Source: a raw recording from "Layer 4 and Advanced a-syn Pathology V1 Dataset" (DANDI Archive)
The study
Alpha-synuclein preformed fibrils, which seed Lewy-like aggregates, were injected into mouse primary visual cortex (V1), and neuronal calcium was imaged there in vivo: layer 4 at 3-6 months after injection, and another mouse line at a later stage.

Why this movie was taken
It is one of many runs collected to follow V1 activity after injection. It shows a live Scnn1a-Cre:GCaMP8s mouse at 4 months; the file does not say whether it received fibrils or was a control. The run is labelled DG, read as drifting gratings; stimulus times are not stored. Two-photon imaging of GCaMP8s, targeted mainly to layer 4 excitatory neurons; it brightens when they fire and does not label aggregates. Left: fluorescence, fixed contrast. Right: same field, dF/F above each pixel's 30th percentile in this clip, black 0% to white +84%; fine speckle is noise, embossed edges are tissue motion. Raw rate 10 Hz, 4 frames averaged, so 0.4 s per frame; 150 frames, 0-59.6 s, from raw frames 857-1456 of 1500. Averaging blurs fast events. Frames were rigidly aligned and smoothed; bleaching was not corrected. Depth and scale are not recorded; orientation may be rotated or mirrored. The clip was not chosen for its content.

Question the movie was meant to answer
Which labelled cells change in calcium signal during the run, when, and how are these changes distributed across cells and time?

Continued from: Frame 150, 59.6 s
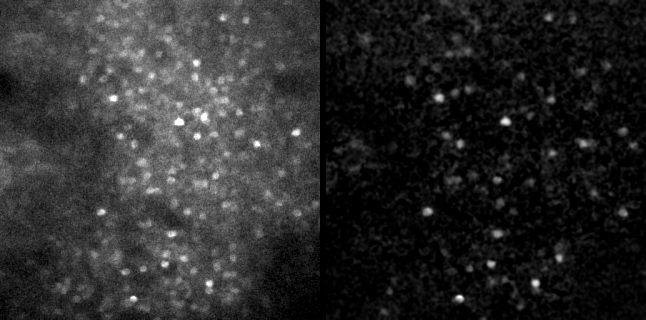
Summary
Layer 4 excitatory neurons receive thalamic visual input and pass it on, largely to layer 2/3. Their spiking admits calcium, which GCaMP8s reports. Throughout this minute, strong activity rotated among scattered cells. Two mid-field neurons were bright together at 6.0 s, but one had been raised since 4.0 s and they faded at different times; four widely spaced cells brightened at 20.0-21.2 s and then diverged. Activity was broadest at 24.4-25.6 s, with about two dozen cells clearly raised, and nearly absent at 30-32 s. An upper neuron dominated at 37.6-38.4 s, then ran down unevenly as lower cells took over. One lower neuron, strong from 42.8 s, outlasted its touching partner after 48.8 s and stayed strongly raised until about 58.8 s. Three mid- and upper-field cells became strong by 57.2 s, then declined unequally. Long signals probably reflect repeated spiking. Beneath this, the whole field brightened and dimmed about every 4 s. Somata lost contrast only at about 3.6-5.2 s, a probable depth shift. The other swings left them sharp, so widespread neuropil activity, partly paced by the gratings, is likelier than focus change.

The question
The movie answers this partly. Strongly raised cells are a scattered minority at any moment, with mostly staggered onsets and durations from under 1 s to about 17 s. The best evidence is activity that persists or rises against falling background: the four-cell group diverging at 21.2-22.0 s, the upper neuron at 37.6-38.4 s, and the lower neuron at 50.0-50.8 s. The pattern at 4.8 s is unreliable, and weak somatic rises within haze, as at 50.0 s, are uncertain. Averaging hides spike timing, and the percentile baseline can absorb sustained firing. Without stimulus times, treatment or outlined cells, the movie cannot give tuning, a fibril effect or the active fraction.

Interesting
1. The background has a 4 s rhythm, with dips at 7.6, 12.0, 15.6, 19.6, 23.2, 36.0, 39.6, 48.0 and 52.0 s. Three of four other grating clips in this dataset share it, at similar times counted from the start of each run; a spontaneous clip from another mouse lacks it. Somatic onsets cluster only weakly in the cycle. Neuropil in mouse V1 does respond to gratings and is coherent over at least 200 um (PMC5519560). Confidence is moderate that the stimulus paces it and lower that neuropil carries it, since the cycle explains only about a quarter of the background variance and an illumination change is not excluded. Stimulus logs would test this.

2. Touching or neighbouring somata share activity, then separate (upper group, 16.4-22.0 s; lower pair, 46.8-48.8 s). Neighbours may share some input yet differ in tuning or inhibition. Confidence is moderate for the divergence and low for its cause. Motion-corrected, neuropil-subtracted traces aligned to grating direction would test this.

3. The same cells return. Two dim-side neurons, one upper and one above the lower tissue, are both raised at 0.0 and 59.6 s, but the upper is the clearer at 38.4 s. They could share a stimulus preference or be unusually excitable. Recurrence is fairly sure; coupling is a guess. Repeated gratings, grey-screen runs and shuffled correlations would separate these.

4. Some persistently bright somata show little dF/F. High expression, raised resting calcium or steady firing could explain this, and stressed cells are possible. Confidence in any cause is low. Cell-attached recording, calcium-lifetime imaging and post hoc phospho-synuclein staining matched to these cells would help.

